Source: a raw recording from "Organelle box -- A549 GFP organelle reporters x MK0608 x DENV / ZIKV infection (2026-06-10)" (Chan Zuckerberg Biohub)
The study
Live A549 human lung adenocarcinoma cells carrying a GFP organelle marker and an mCherry virus reporter are imaged with or without dengue or Zika virus, in MK-0608 (an inhibitor of viral genome replication) or DMSO (vehicle).

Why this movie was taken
It is one field of well 04, uninfected with 30 µM MK-0608, one of 9 fields in this condition; it allows comparison with uninfected DMSO and with Zika-infected wells with or without drug. Top left: GFP-TOMM20 (mitochondrial outer membrane), maximum projection that may miss part of the cell depth. Top right: label-free phase, one plane. Bottom left: mCherry pAL17, a Zika translocation sensor; from general knowledge, such sensors are anchored in the endoplasmic reticulum and enter the nucleus when cut by viral protease. Bottom right: merge, GFP green, mCherry magenta. Spinning-disk confocal, 0.352 µm per pixel. Four frames, at 0, 6, 12 and 18 h after the first; cells can move, divide or detach unseen between them. Fixed contrast, gamma 0.7; brightest parts can saturate. Bleaching, drift and focus are uncorrected. Fields of one well may overlap and are not independent replicates.

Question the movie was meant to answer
In uninfected cells given the antiviral, do the mitochondrial network, the sensor's location and the cells' shape or number change over 18 h, and if so how?

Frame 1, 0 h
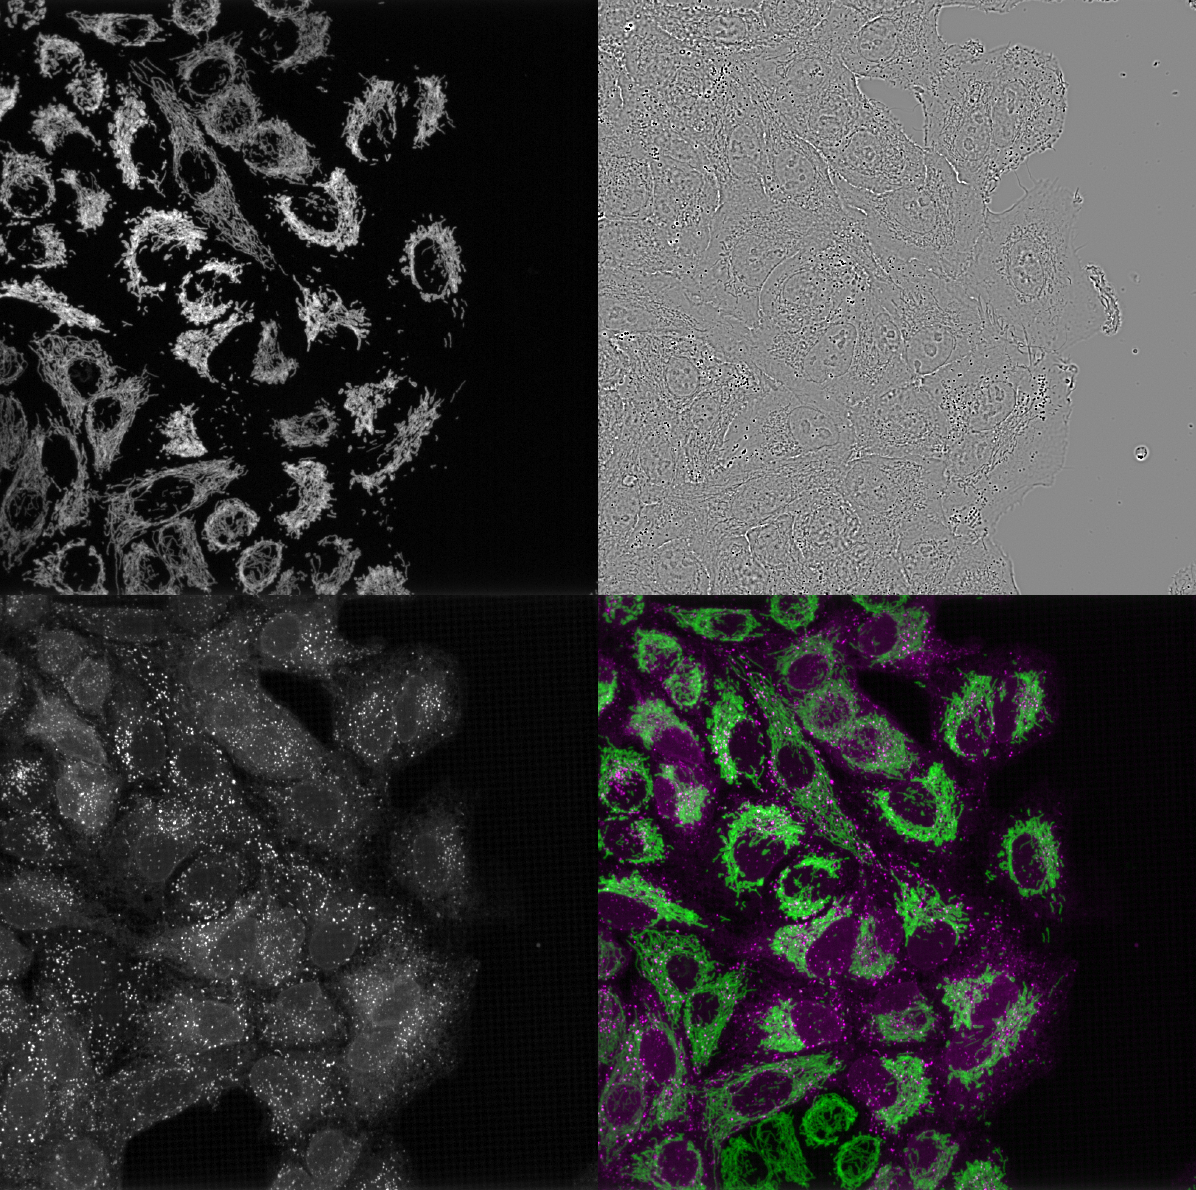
These A549 cells form an epithelial sheet with a free edge, where the outermost cells spread broad, thin lamellae onto open substrate. GFP-TOMM20, part of the import machinery on the mitochondrial outer membrane, outlines a network that fusion, fission and transport along microtubules normally keep remodelling. The pAL17 sensor should stay tethered to the ER unless Zika protease cuts it and frees mCherry to enter the nucleus. MK-0608 targets viral RNA synthesis, so with no virus here the field tests whether the drug itself, or time in culture, disturbs the cells.

At the start the sheet looks healthy: cells are flat and mostly in contact, with nuclei and nucleoli visible in phase. Mitochondrial form varies between neighbours. Some cells hold long, thin, branching tubules, others pack shorter, thicker elements into crescents beside the nucleus, leaving their lamellae nearly empty. Such variety is common in cultured lines and cannot be assigned to the drug from one time point.

The sensor gives a diffuse haze plus many cytoplasmic puncta, perhaps lysosomes holding acid-resistant mCherry. Nuclei are not dark: many match or slightly exceed their cytoplasm, so this is the uninfected baseline. A few cells near the lower edge carry GFP-TOMM20 but almost no sensor, and so cannot report on protease.

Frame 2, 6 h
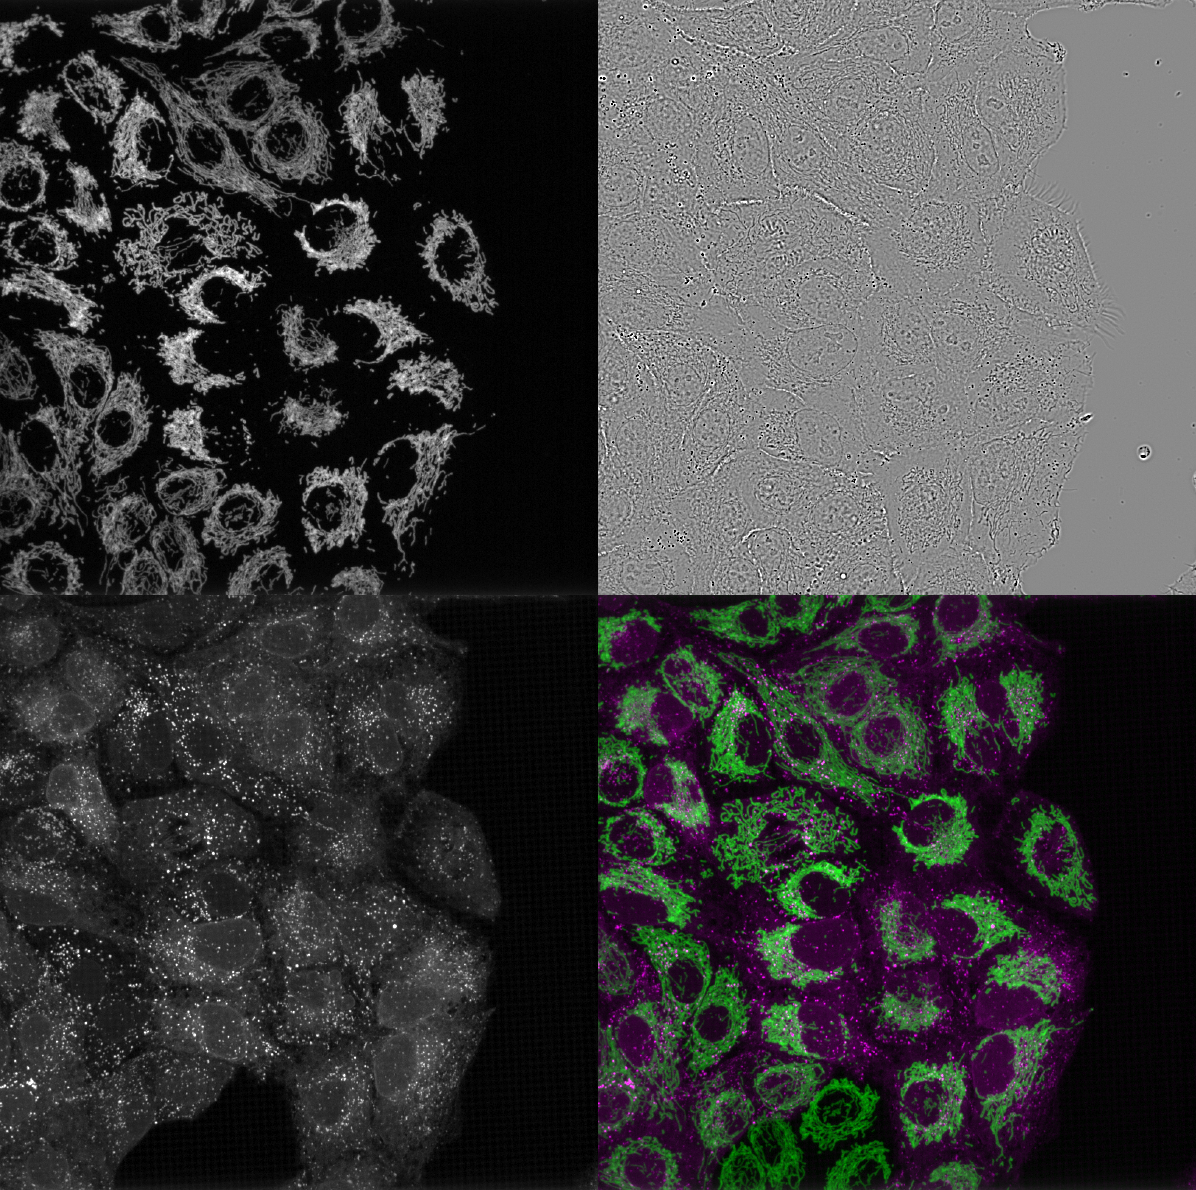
The sheet is still migrating in the drug, and cells are entering mitosis, although the number of mitochondrial networks in view has not yet risen. The internal gap near the upper part of the free edge has closed and the front has advanced around the notch above it, so bare substrate falls from about 23% to 19% of the field. Closure probably reflects actin-driven lamellar spreading plus cell shuffling.

The clearest mitochondrial change is in one broad cell inside the sheet: its dense crescent is now a loose, sprawling set of curly tubules. Phase shows irregular clumps at its centre, and the sensor is excluded from matching dark patches. This cell is probably in early mitosis, with condensed chromosomes and altered microtubule attachment of mitochondria. One outermost cell may be entering mitosis too: its broad lamella has been drawn in, leaving retraction fibres, and its clear nuclear outline has given way to coarse clumps. Such margin retraction typically accompanies mitotic entry as focal adhesions are taken apart (PMC9106588), though ordinary edge retraction could leave similar fibres. Elsewhere the crescents and fine networks persist, with no sheet-wide fragmentation.

The sensor keeps its haze, puncta and baseline nuclear signal, as expected without viral protease, and the sensor-poor cells remain dark.

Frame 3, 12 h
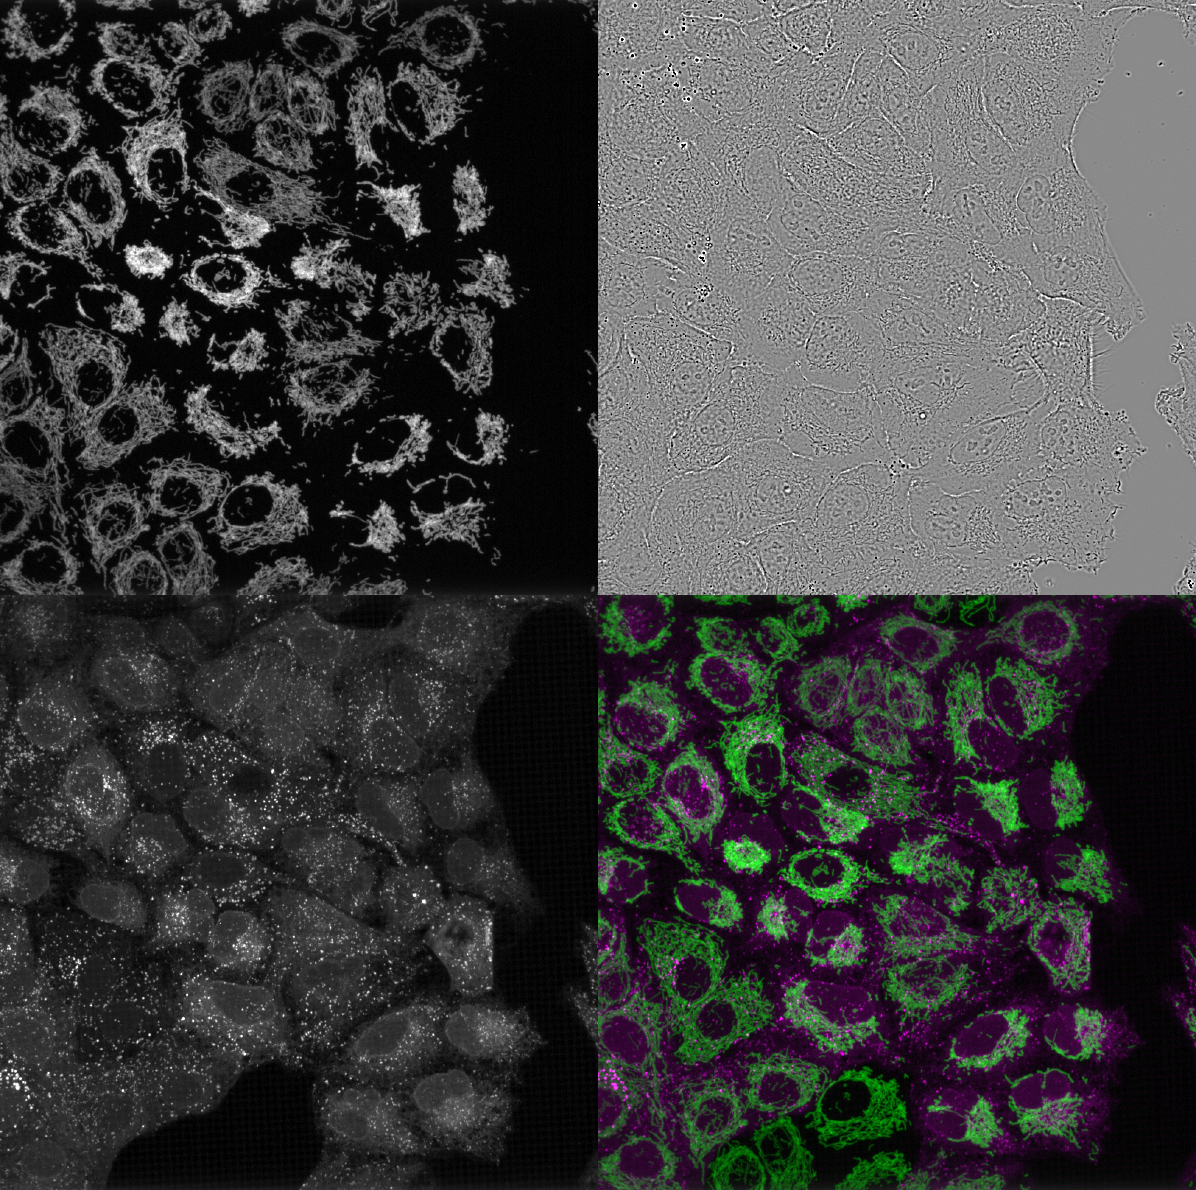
Division now adds cells to the sheet as it migrates in MK-0608. Roughly forty mitochondrial networks have become a little over fifty, though cells also cross the field's borders. The broad cell suspected of mitosis is gone, and small cells with compact mitochondria occupy its area. The edge cell that had drawn in its lamella has likewise given way to two similar, sensor-dim cells sharing one lamella. Inside the sheet, a sensor-bright cell with a very large nucleus has been replaced by two small sensor-bright cells, and near the top two neighbours with dim GFP-TOMM20 by four tightly packed, equally dim ones. These look like daughters that inherited similar reporter levels, although six hours between frames prevents lineage tracing.

Another edge cell is probably in mitosis now. Its sensor is excluded from irregular, chromosome-like patches where phase shows clumps, and its drawn-in, straight margin bears retraction fibres. Its mitochondria are still tubules packed around this central region. The front has advanced elsewhere, and cells from across the gap now appear opposite it.

Mitochondria remain tubular across the sheet. The tight clusters fit small daughters that have not fully respread, rather than drug-induced fragmentation. Sensor puncta and baseline nuclear signal persist. The lower sensor-poor cells remain attached and dark, and another sensor-poor cell now enters at the top border.

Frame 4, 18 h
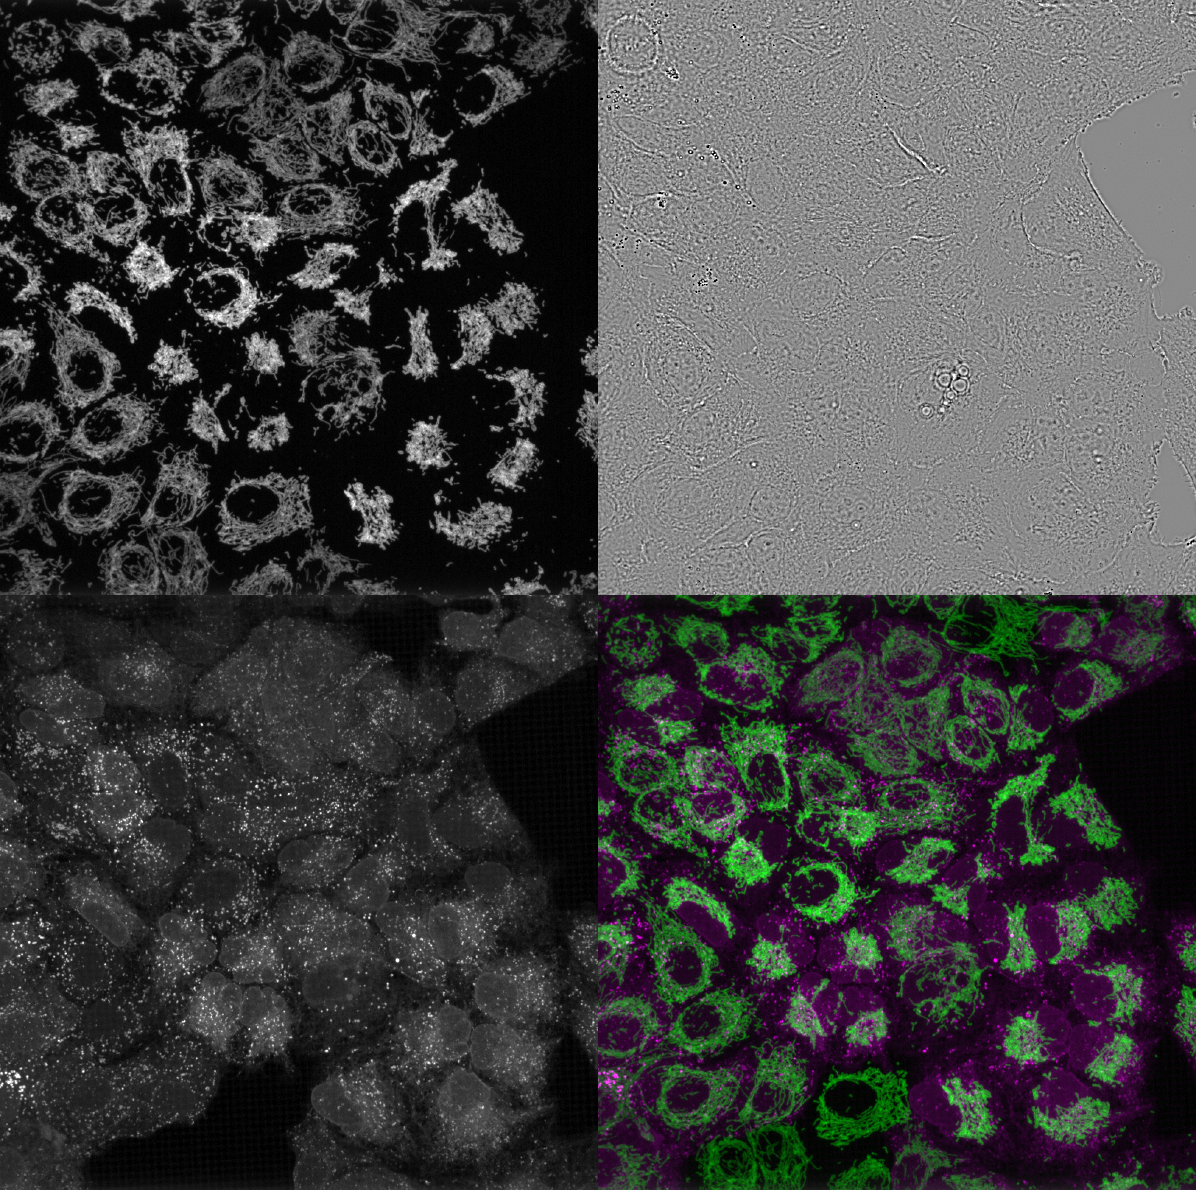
The sheet keeps closing its gap and producing new cells in MK-0608: networks in view rise from the mid-fifties to the mid-sixties, and bare substrate falls from about 11% to 4% of the field. The two fronts have met, leaving two cell-free pockets that reach the field's border. The mitotic-looking edge cell is gone, and small sensor-bright cells, perhaps including its daughters, lie there behind continuous cells. The smooth margin on the upper pocket was already forming and has straightened, suggesting actomyosin tension.

An interior sensor-bright cell with one mitochondrial crescent has been replaced by two adjacent small ones with compact clusters, probably its daughters. Several such small cells have nuclei in rounded lobes around the organelle cluster. These may be nuclei indented by crowded organelles or reassembled in pieces after mitosis. In the upper corner farthest from the gap, a rounded cell holds short, dispersed mitochondria, as expected when fission accompanies mitosis.

One interior cell's tubules now curve around dark round spaces beneath a cluster of refractile vesicles. These may be vacuoles or an engulfed apoptotic body; neighbours lack them.

Elsewhere mitochondria remain tubular, though more cells near the former edge hold them in compact juxtanuclear clusters, perhaps reflecting crowding. The sensor shows no sheet-wide nuclear shift. Whether MK-0608 slows growth or promotes clustering cannot be judged from this field alone.

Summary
This A549 sheet combines migration, division and mitochondrial remodelling: lamellae carry the front onto open substrate, while mitochondria are arranged around the nucleus and redistributed at mitosis. At 0 h the sheet was flat, with a free edge and an internal gap. By 6 h that gap had closed, and one broad interior cell with sprawling mitochondrial tubules and probable condensed chromosomes appeared mitotic; an edge cell with retraction fibres may have been entering mitosis. By 12 h small, similar cells occupied both areas, another edge cell looked mitotic, and mitochondrial networks had risen from just over forty to the mid-fifties. By 18 h they reached the mid-sixties, and the sheet had met cells from across the gap, leaving two cell-free pockets, one with a smooth, probably tensile margin. Mitochondria stayed tubular in most cells, but compact juxtanuclear clusters became commoner near the former edge, some beside lobed nuclei. One cell contained round, refractile inclusions. The uncleaved sensor should remain ER-tethered; its haze, puncta and baseline nuclear signal persisted throughout.

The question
The movie answers this partly. Networks in view numbered about 46, 42, 56 and 66 at 0, 6, 12 and 18 h, so the rise came after 6 h; division contributed, but so did cells crossing the borders. Bare substrate fell from about 23% to 4% of the field, and from 6 h the mean area per cell fell. Mitochondria showed no sheet-wide fragmentation in any frame, but compact clustering increased at 12 and 18 h. The sensor showed no consistent nuclear shift: typical nuclei held 0.85 to 0.95 of the surrounding signal at every time, and some exceeded it. In a Zika-infected DMSO field at 18 h, clearly translocated nuclei exceeded their surroundings at least threefold, so weak nuclear mCherry alone cannot be taken as infection. Two uninfected DMSO fields also closed their gaps and contained compact clusters and lobed nuclei, so these do not require the drug. They do not exclude slower growth or mild mitochondrial stress, which need density-matched counts from all fields.

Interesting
1. Mitochondria gather beside the nucleus as cells crowd (12–18 h), sometimes with a lobed nucleus. Both features occur in uninfected DMSO cells, so recent division or lost spreading is the simpler cause. A drug contribution remains possible, since 2'-C-methyl ribonucleotides can inhibit mitochondrial RNA polymerase (PMC3499576). The clustering is fairly sure, its cause unknown. Compare density-matched DMSO cells, and measure membrane potential and mitochondrially encoded proteins.

2. Probably mitotic cells differ: the interior cell at 6 h and the edge cell at 12 h keep tubules while chromosomes appear condensed, whereas the rounded 18 h cell has short, dispersed mitochondria. They may be at different stages, since mitotic kinases drive mitochondrial fission (PMC8595210), or fission may vary between cells. Confidence is moderate that they are mitotic, low on the order. Image every few minutes with a DNA dye and inhibit Drp1, the main fission enzyme.

3. Four cells near the lower edge carry GFP-TOMM20 but almost no sensor in every frame, and another appears at the top from 12 h. They may have lost or silenced the reporter, or never received it. The lack of signal is very sure. Sort them, test for the transgene, and exclude them from infection scoring.

